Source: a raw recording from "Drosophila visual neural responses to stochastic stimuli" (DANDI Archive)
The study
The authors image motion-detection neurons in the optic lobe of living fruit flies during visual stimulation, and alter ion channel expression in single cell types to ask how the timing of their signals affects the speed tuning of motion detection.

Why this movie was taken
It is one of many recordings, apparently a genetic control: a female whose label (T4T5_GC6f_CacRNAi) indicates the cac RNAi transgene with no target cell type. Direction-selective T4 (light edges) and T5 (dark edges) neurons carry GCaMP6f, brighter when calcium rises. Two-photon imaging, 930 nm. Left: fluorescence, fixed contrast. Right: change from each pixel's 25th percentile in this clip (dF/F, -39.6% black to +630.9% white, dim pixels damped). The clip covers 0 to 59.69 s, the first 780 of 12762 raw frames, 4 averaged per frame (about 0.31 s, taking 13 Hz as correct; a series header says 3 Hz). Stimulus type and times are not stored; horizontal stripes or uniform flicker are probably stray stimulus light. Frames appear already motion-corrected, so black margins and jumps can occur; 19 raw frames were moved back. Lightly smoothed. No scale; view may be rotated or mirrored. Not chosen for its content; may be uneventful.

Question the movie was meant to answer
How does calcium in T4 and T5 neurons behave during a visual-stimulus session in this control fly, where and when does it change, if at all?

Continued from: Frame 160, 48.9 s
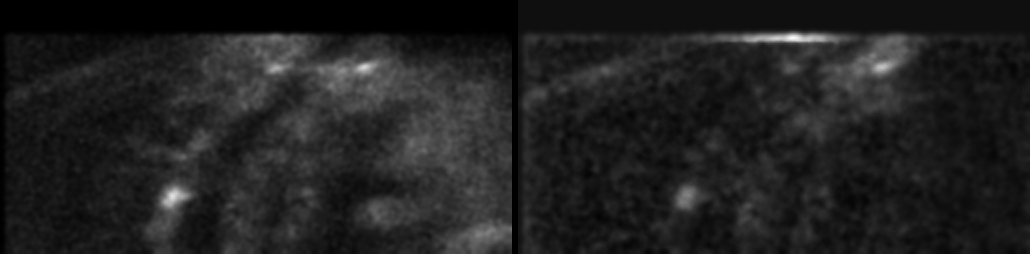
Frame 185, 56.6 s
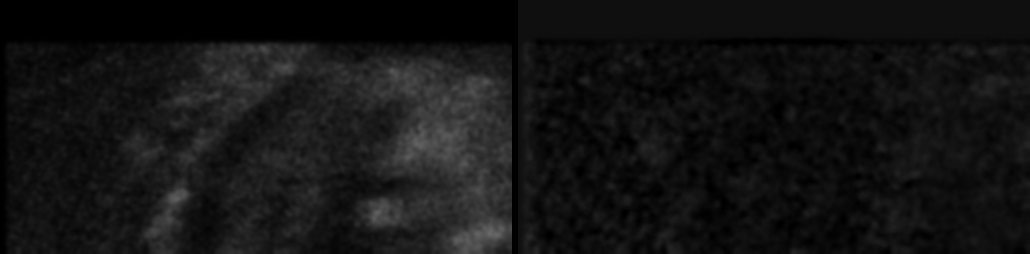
T4 and T5 return to rest after the fourth sweep and are silent by 56.6 s. The last modest calcium, in the upper patch across the gap, is still present at 50.2 s, near baseline by 52.9 s and gone by 55.4 to 56.6 s. Over the same seconds the diffuse stray light drops to the low level it had at the start, so this sweep, like the second, probably came from a dark edge that left the screen dark behind it. With that edge gone, synaptic drive stops and calcium is cleared. Weak patches along both regions at 50.2 s accompany tissue displacement, which probably exaggerates this tail.

The lower-strip focus seen at 48.9 s also fades without a sweep or a clear partner, while a compact structure remains there at rest, favouring a focal change over a response.

The long fibre is still faintly visible at 52.9 and 54.2 s beside silent columns, so its visibility during the fourth sweep probably owed more to focus than to calcium. With bouts starting about 10 to 13 s apart, this pause fits an interval between stimuli.

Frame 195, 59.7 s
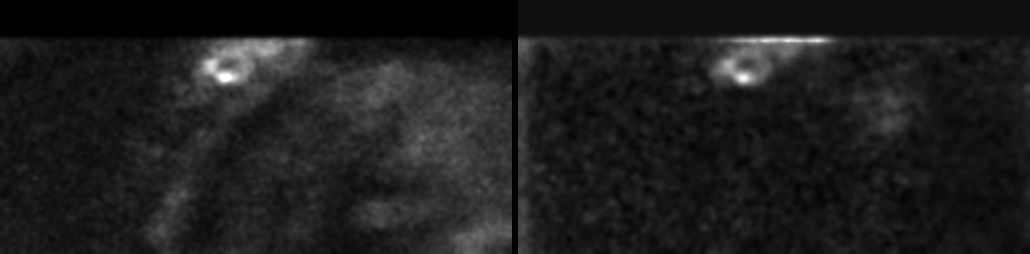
A fifth bout of T4/T5 activity begins at 59.7 s, again at the upper end of the retinotopic map. Within about 0.3 s, calcium rises from near baseline to an intense ring-shaped cluster with a band above it, on the strip's outer side where the first downward sweep began, while the lower strip stays near rest. A weak patch brightens across the gap, fitting partner arbors just starting to respond or partly out of plane. The ring may be active neurites around an unlabelled core; a cell body with a dark nucleus is less likely within neuropil.

The diffuse stray light has been climbing again since about 57 s, so another light edge is probably crossing the screen. As that rise began, the lower strip brightened modestly, from about 57.5 s with a peak at 58.2 s, while landmarks stayed in place, then fell to near baseline by 59.1 s. The same sequence opened the first sweep, so these columns perhaps detect the stimulus appearing, and this bout may also travel downward. The clip ends before that can be seen.

This control shows repeatable, local responses, but cannot reveal what cac loss would do.

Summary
T4 and T5 turn ordered light- or dark-edge inputs from neighbouring points of the eye into direction-selective depolarisation. Calcium then enters, partly through voltage-gated channels, and GCaMP6f reports it. Here the cells were silent most of the time, and their low resting fluorescence outlined the arbors.

Short, local bouts broke this silence. After a brief lower-strip rise peaking near 8.6 s, calcium swept down the retinotopic map from 10.8 to about 13 s, and again from about 23.4 to 25.5 s. It swept upward from about 33.8 to 36.3 s and from 46.2 to 48.9 s. A fifth bout began at the upper end at 59.7 s. All four sweeps kept the same pace, just under 2 s for the imaged map. Individual columns rose within about 0.3 to 0.6 s, and most faded within 1 to 3 s as drive probably ended and calcium was cleared.

The downward sweeps were strongest in the strip's outer fringe and the upward ones in the strip beside the gap, as expected of cells with opposite preferred directions whose axons end in neighbouring lobula plate layers. Activity across the gap advanced in parallel, perhaps in dendrites of the same cells.

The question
The movie answers this in good part. Calcium in T4/T5 rises in a few neighbouring columns at a time, with bouts starting about 10 to 13 s apart, and moves along the map. The activity is in the lower outer fringe at 12.9 s, late in a downward sweep. It is in the mid-strip at 34.5 s and lower at 46.8 s, early in two upward sweeps, and at the upper end at 59.7 s. At 0 s there is no response.

The stimulus log is missing, but diffuse light over the field, probably stray light from the screen, gives its outline. It climbs from about 8 s, stays high until about 22 s, falls, climbs again from about 32 s, is low again by 53 s and climbs from about 57 s. The first, third and fifth bouts thus come as the screen brightens, and the second and fourth as it darkens. Five other control flies show the same rises and falls of light; all five respond near the times of the first and third bouts, and four near the second and fourth. Visual drive is therefore very likely. Between sweeps the cells stay silent whether the screen is dark or lit, so they report motion and not brightness.

T4 cannot be separated from T5 directly, nor dendrite from terminal, and tissue displacement makes amplitudes and decay times unreliable. Control flies say nothing about the effect of cac loss.

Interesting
1. Opposite sweeps used neighbouring arbors. The response in the outer fringe was 2.0 and 1.5 times that in the strip beside the gap during the downward sweeps, but only 0.6 and 0.3 times during the upward ones, and other control flies show a similar split. I am fairly confident that these are two lobula plate layers with opposite preferences, but cannot say which. Edges in four directions with a neuropil counterstain would name them.

2. Each pair of sweeps was probably a light edge driving T4, then a dark edge driving T5. Confidence is moderate to high for the edges, because the light rises and falls accordingly, and lower for the cell types. The region across the gap responded about as strongly as the strip side in the dark-edge sweeps (ratio 1.0 to 1.1) but only about half as strongly in the light-edge ones (0.5 to 0.6). It might hold more T5 arbors, but this is a guess, since focus also changed. Imaging T4 and T5 with separate drivers would test it.

3. The lower strip brightened briefly just as the light began to rise before the first and fifth bouts (about 8 and 57.5 s). A weaker rise at 22.2 s coincided with a focal change, and before the third bout only the outer fringe showed faint early activity. These columns might detect the edge appearing. My confidence is low to moderate. Presenting a stationary edge before it moves, over many trials with a calcium-independent reference marker, would separate this from tissue movement.

